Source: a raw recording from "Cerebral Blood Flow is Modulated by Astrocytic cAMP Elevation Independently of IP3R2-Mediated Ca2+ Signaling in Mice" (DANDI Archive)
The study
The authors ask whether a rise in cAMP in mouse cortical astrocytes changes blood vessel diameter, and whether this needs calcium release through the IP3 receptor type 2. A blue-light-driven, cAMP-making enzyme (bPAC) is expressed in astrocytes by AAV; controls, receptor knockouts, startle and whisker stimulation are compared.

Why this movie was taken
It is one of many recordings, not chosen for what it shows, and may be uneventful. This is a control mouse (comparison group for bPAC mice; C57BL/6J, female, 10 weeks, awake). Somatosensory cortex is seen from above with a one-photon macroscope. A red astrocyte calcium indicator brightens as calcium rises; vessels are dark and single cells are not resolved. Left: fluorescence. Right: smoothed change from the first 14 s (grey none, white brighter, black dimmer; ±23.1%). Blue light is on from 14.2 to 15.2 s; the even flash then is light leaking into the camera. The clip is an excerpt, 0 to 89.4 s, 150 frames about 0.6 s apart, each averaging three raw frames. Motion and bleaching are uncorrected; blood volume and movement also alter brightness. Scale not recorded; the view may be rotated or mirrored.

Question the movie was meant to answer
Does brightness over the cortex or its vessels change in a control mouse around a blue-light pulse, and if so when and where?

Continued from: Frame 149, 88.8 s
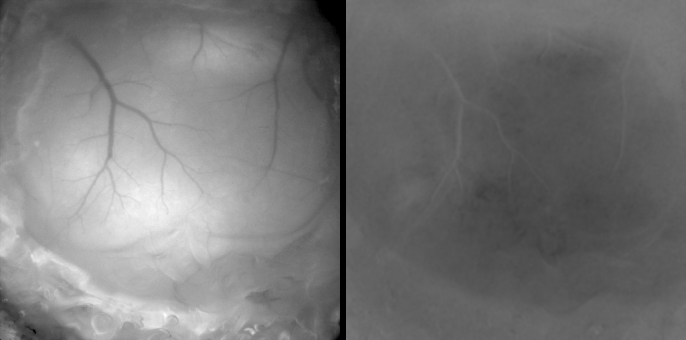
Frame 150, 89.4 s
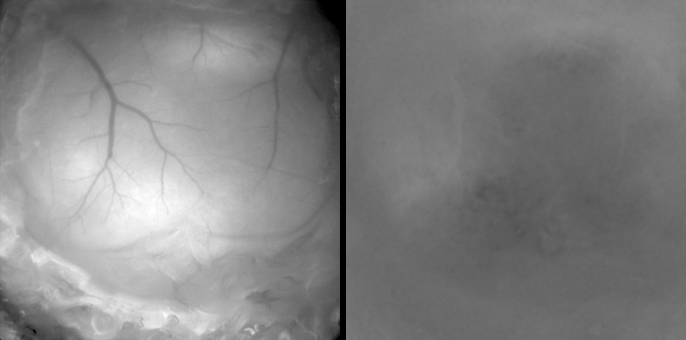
The astrocyte network is still raising its calcium in this fifth, probably spontaneous event when the clip ends, so its peak goes unseen. In 0.6 s most cortex climbs from roughly 8% to about 4% below its first-14-s average. Cortex on the outer side of the main trunk leads, nearly reaching that average, while cortex between the lower branches stays lowest. This order recurs from the third and fourth events, which supports consistent regional differences in answering a shared drive, probably noradrenaline. Tissue outside the window also brightens, so scattered glow or lower blood volume may contribute.

The main vessel tree loses nearly all its pallor in that single step, leaving a thin pale line along the trunk, and the second large and small edge trees fade with it. Vessel muscle is unlikely to relax so fast everywhere, and the brain shifts back at the same moment, so movement explains the pallor better than narrowing. The main trunk's dark profile itself is still about 5% narrower than at rest, so a mild constriction may outlast the movement.

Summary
Cortical astrocytes raise calcium together, probably when arousal-linked noradrenaline makes them release stored calcium. Pumps then clear it. In this control mouse, the pooled astrocyte signal rose and fell repeatedly. It started about a tenth below its first-14-s average, peaked near 5.4 s at about 22 to 24% above, and was back near its starting level by 10.2 s. A smaller rise surrounded the blue-light pulse, peaking near 18.0 s and reaching its floor by 27.6 s. Two further rises peaked near 45.0 and 65 s, and a fifth was still climbing at 89.4 s. Floors sank from about 15% to 20% below average; bleaching probably explains only part, since the same mouse drifted about 3% under anaesthesia, where no such rises occurred.

At the onset of each rise the main trunk's dark profile narrowed by about 5 to 9% (about 2% around the pulse) and, in the four completed rises, recovered over several seconds, while the second large tree hardly changed. Mild constriction is possible, but slight brain shifts at several onsets mean movement or focus may contribute. After the peaks all the surface trees darkened by similar shares of their own contrast, without widening beyond rest, which suggests added blood. Blood volume and movement probably shaped the cortical signal too, so its calcium share is uncertain.

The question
Partly. Cortical brightness did rise around the pulse. Leaked light hides 14.2 to 15.2 s, but most cortex was still near average at 16.2 s, up from about 15% below at 13.2 s. It peaked near 18.0 s, strongest beside the main trunk and weakest between the lower branches, and had fallen to about 10% below by 21.6 s. The vessel trees darkened from about 18.0 s, most clearly at 19.2 to 19.8 s, without widening.

bPAC-made cAMP cannot be the cause here. Nor can light be credited securely, because similar rises peaked without it at 5.4, 45.0 and about 65 s, and another was under way at 89.4 s. In a second awake recording of this mouse the same pulse was followed by no rise, and of two other control mice only one rose after it. Indicator photoactivation is therefore unlikely; one pulse here cannot separate light-evoked arousal from coincidence.

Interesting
1. Large shared rises recurred without light, with peaks about 13 to 27 s apart. They could track spontaneous arousal; their absence under anaesthesia fits. I am confident of the rises, but not of their cause. Pupil, movement and noradrenaline-sensor recordings, with noradrenergic blockade, would test this.

2. Cortex on the outer side of the main trunk was usually among the dimmest at rest, yet led the first, third and fifth rises and was among the leaders in the fourth, while cortex between the lower branches lagged from the second rise on. Its astrocytes may answer a shared drive more strongly, or local blood volume or indicator expression may differ. The pattern is fairly secure, the explanation is not. Haemoglobin-corrected imaging, a calcium-insensitive fluorophore and expression mapping would help.

3. The main trunk narrowed at the onset of each rise and then relaxed, and it also narrowed during spontaneous rises in another awake recording of this mouse but stayed steady under anaesthesia. I am fairly confident of the change in profile and unsure that it is true constriction. During running, pial vessels have been seen to dilate and most dural ones to constrict (PMC4181491), so the vessel's identity matters. Plasma-dye two-photon diameter measurements with motion correction, artery labelling and IP3 receptor type 2 knockouts would test it.

